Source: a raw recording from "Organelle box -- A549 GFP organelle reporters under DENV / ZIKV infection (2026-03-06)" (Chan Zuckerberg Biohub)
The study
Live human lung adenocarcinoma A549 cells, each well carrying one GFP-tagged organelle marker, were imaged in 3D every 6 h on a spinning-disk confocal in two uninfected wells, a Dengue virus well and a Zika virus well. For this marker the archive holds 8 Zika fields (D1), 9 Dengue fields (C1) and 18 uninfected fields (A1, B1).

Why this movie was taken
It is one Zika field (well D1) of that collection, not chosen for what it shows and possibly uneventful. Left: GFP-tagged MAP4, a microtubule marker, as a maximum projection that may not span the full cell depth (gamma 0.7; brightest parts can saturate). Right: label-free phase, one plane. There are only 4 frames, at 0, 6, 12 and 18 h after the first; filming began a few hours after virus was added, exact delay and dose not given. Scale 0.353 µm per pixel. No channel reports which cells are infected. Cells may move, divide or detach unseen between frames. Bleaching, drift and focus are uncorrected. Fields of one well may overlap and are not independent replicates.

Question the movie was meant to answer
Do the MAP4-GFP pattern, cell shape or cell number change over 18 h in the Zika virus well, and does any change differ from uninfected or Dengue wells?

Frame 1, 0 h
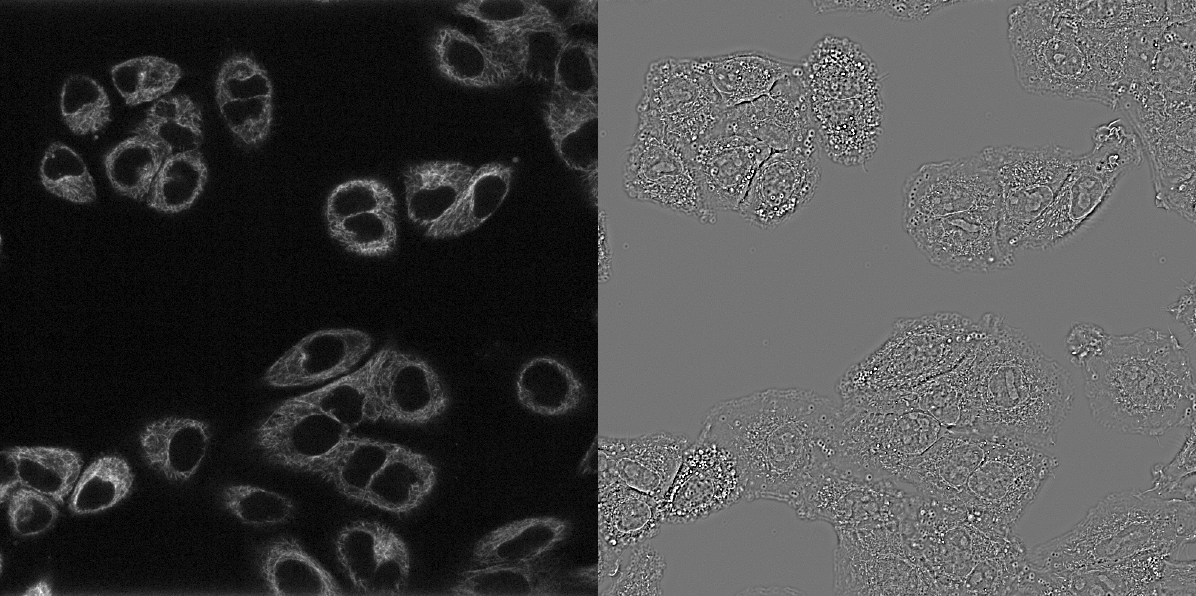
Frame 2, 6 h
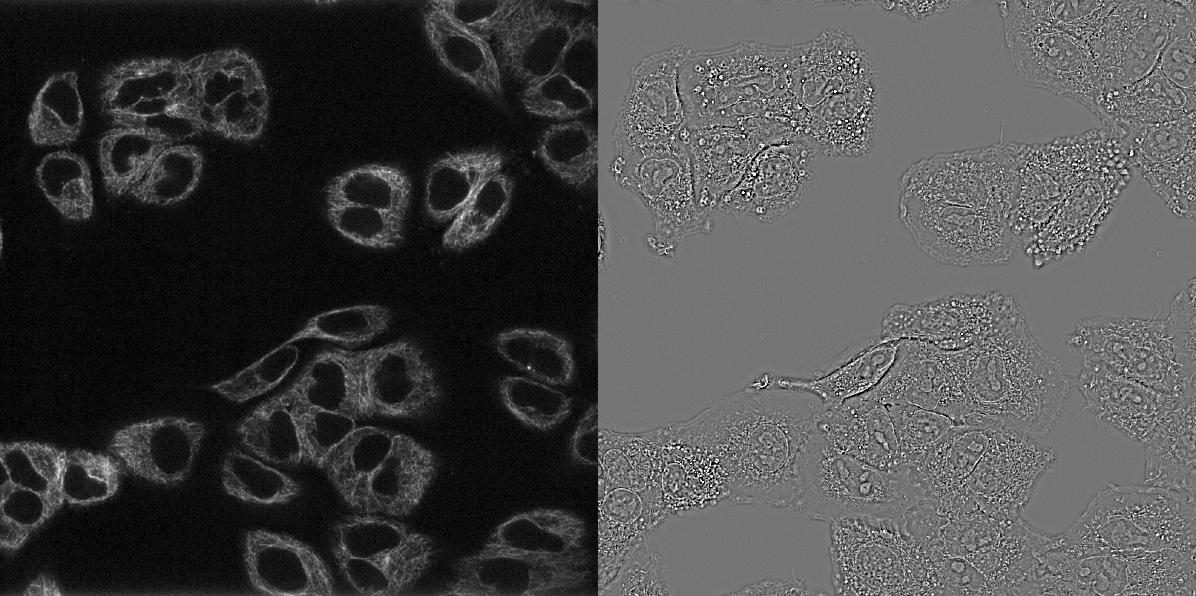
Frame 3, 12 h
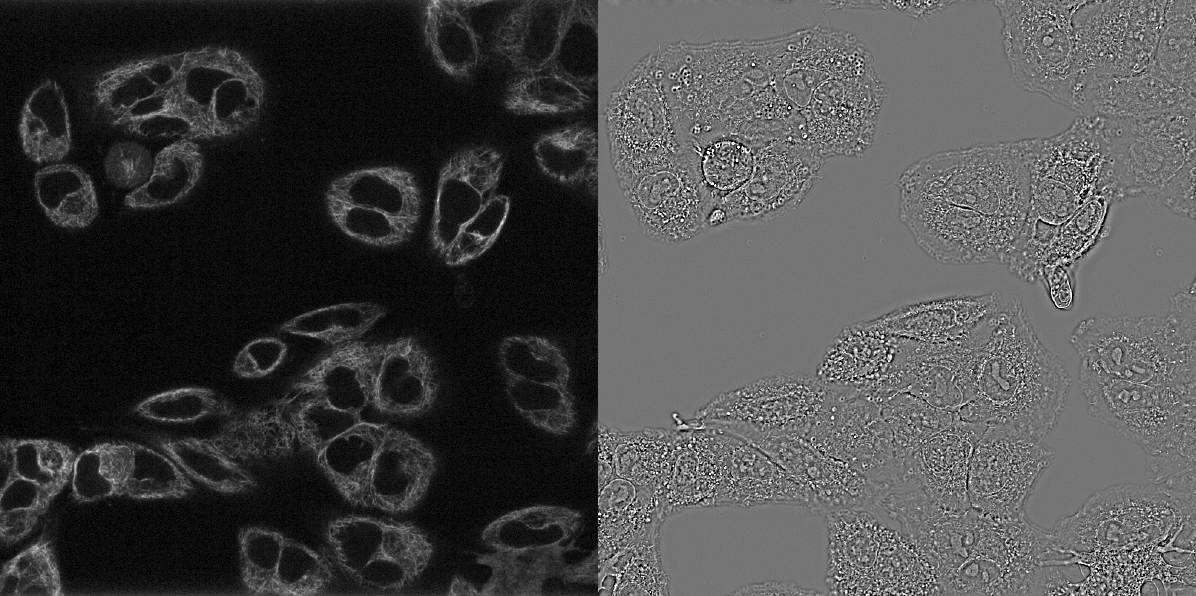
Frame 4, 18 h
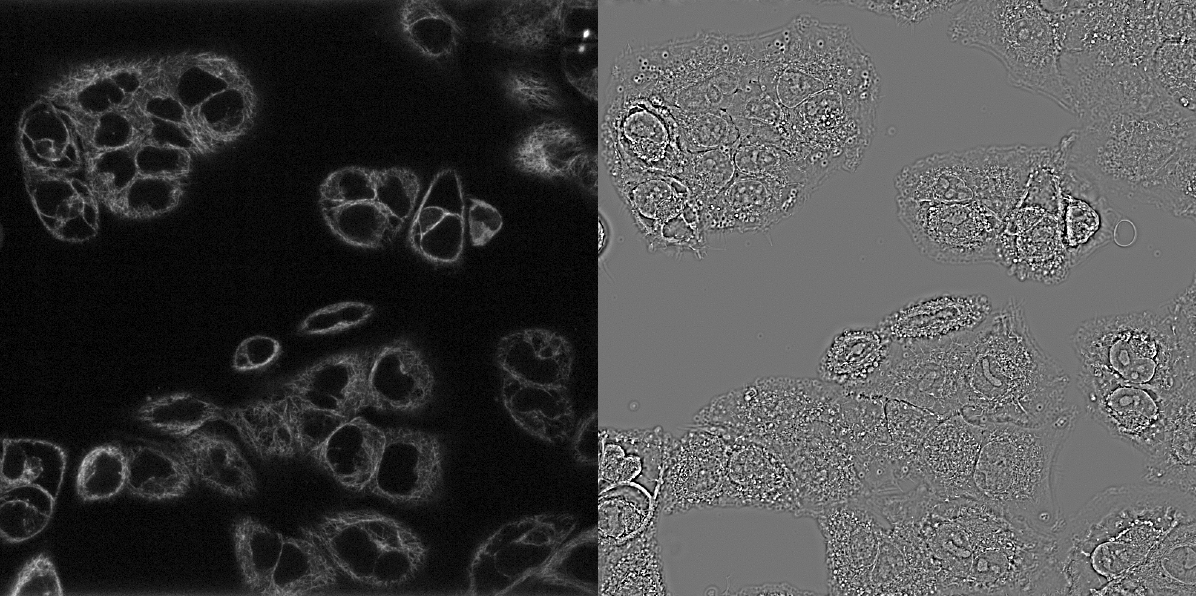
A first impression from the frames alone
Cytoplasm splits into nucleus, granular juxtanuclear zone and smooth MAP4-free spaces, with microtubules pushed to rims and strands. Seen: by 18 h these cells lose their open MAP4 mesh. Smooth rims and thin strands bound large phase-smooth spaces, while the nucleus and an adjoining granular zone sit apart in their own outline. The granular pair starts to change by 12 h; the others are clear only at 18 h, and many neighbours keep filamentous networks. Known: Zika can gather ER beside the nucleus, cause ER-derived vacuoles, and in A549 cells form a microtubule cage around nucleus and replication sites. Inference: the spaces may be vacuoles that displace the network and the granular zone may be a replication compartment. Neither virus nor ER is labelled. The summary found the same pattern in two other Zika fields and no clear equivalent in two uninfected fields, but a partial version in one Dengue field.

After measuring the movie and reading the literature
Zika-well cells hollow out, pushing microtubules aside
By 18 hours of filming, about 16 cells in three fields of one Zika virus well, and none in two uninfected fields, had large clear spaces that squeezed their microtubules into rims and strands, which fits known Zika damage although no label shows which cells were infected.

First, what could not be tested: no label marks virus, ER or any vacuole membrane, z-stacks were unavailable, and there is one Zika well. The cause is therefore inferred.

At the start the affected cells look like their neighbours: an open mesh of MAP4-decorated microtubules, a dark nucleus, often a denser mound beside it. By 18 h large MAP4-free spaces fill much of the cytoplasm at 3 of 3 named sites, and microtubules are left as rims and strands. In 4 of 6 named cells the nucleus and a granular, MAP4-containing zone clearly share a separate outline. The spaces are as dark as nuclei in GFP at most points, while granular zones keep 58-79 grey levels. Phase smoothness is measured only in the lower-left pair; elsewhere it overlaps nuclei and rests on the eye. The granular pair is the weakest site.

A maximum projection cannot make a hole where projected planes contain microtubules, but it may miss planes and superpose outlines. Phase borders support real spaces, yet overlap is not excluded.

The pattern repeats in 2 of 2 further Zika fields. In shuffled 18 h tiles I counted about 16 cells with outlined spaces in three Zika fields, none in two uninfected fields and one in a Dengue field. I had seen the fields before, some cells were doubtful, and total cells were not counted. An automatic detector failed its positive control. MAP4 coverage also fell in one uninfected field, and phase contrast also rose in the Dengue field. Association with this Zika well is seen; a viral cause is not.

The best explanation (about 72%) joins two known effects. Zika causes ER-derived vacuolisation with paraptosis-like death, according to a review and follow-up papers; the original could not be opened. In A549, the nearest paper that I opened shows viral vesicles clustered beside the nucleus, with a microtubule cage around both. In another cell line this compartment matures between 12 and 24 h and later for Dengue. Other vacuole types remain possible, and juxtanuclear mounds at 0 h and in uninfected fields mean that the granular zone alone proves nothing.

What may be new is narrow: five cells in two fields keep a nucleus-plus-granular unit while spaces open between frames 6 h apart. Whether microtubules are pushed aside or lost first is untested. The record reports no result and has no paper. This is a clear live example of probably known cytopathology, of modest interest.

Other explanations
1. Vacuoles of another membrane source, such as macropinosomes (about 12%): described in A549 after drugs (abstract only); no membrane label here separates them. 
2. Virus-independent stress or a well difference (about 8%): one Zika well only, and two vacuolated cells in the Dengue field. Against: 0 in two uninfected fields with the same imaging. 
3. Gaps, folds or overlapping cells (about 6% as the general cause; about 25% for the granular pair, where outlines meet and a shrunken cell lies alongside): single-plane phase and a projection cannot exclude it. Against: one continuous MAP4 rim surrounds space and nucleus in the island, lower-left and ZIKV_6 cells. 
4. Division, rounding or focus drift (about 2%): mitotic cells show diffuse MAP4 with a spindle, and neighbours keep sharp filaments.

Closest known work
Nearest opened: PMC13288479. Zika and West Nile in A549; viral vesicles cluster on one side of the nucleus at the MTOC, inside vimentin, with a microtubule cage around vesicles and nucleus. Same cell type and same nucleus-plus-compartment arrangement. Differs: fixed, virus-labelled immunofluorescence, and the search for 'vacuol' returned no passage on vacuoles. Left as new: seeing large spaces and the retained nucleus-plus-granular unit in the same live cells. 
PMC8699624 (opened): Zika in SNB19 cells; toroidal viroplasm beside a bean-shaped nucleus with microtubule cage and core; mature in 23% of infected cells at 12 h and 79% at 24 h; Dengue mature at 48 h. No vacuole passage returned. 
PMC6971992, PMC9555206, PMC7508361 (opened): review and examples of Zika vacuolisation (neural progenitors, myoblasts); no MAP4 imaging in the passages read. 
PMC5470047 (Monel 2017; not openable; known only through citing papers): massive ER-derived vacuolisation in HeLa, fibroblasts and astrocytes. It may contain microtubule or A549 images that I could not check. 
PMC5340982 (not openable): not used as evidence.

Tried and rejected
Measurements that failed or went against the reading: 
Automatic detector of MAP4-dark, phase-smooth patches: failed its positive control (zero in the main field at 18 h) and marked gaps between cells; scored by itself it would favour uninfected (0.46%) and Dengue (0.58%) over main Zika (0.00%). Discarded. 
MAP4-positive share of cell area, 12 to 18 h: Zika 0.37 to 0.32, 0.57 to 0.49, 0.63 to 0.60; but uninfected 0.61 to 0.65 and 0.52 to 0.47, Dengue 0.64 to 0.66. Not specific. 
Whole-field phase SD: rose in Zika and also in Dengue (29.8 to 33.8); does not separate conditions. 
Long phase edges at 18 h: Zika 0.22, 0.22, 0.09%; uninfected 0.00, 0.00%; Dengue 0.03%. But uninfected and Dengue fields had 0.05-0.07% at earlier frames. Weak support. 
Phase SD of island and pair spaces overlaps nuclei. 
Region growing leaked through rims at most thresholds. Background ROI in a check was misplaced and replaced in a check. 
Fisher test on tiles (11/12 against 0/8, p = 7e-5) is not evidence about virus: tiles share one Zika well, may overlap and were only partly blind.

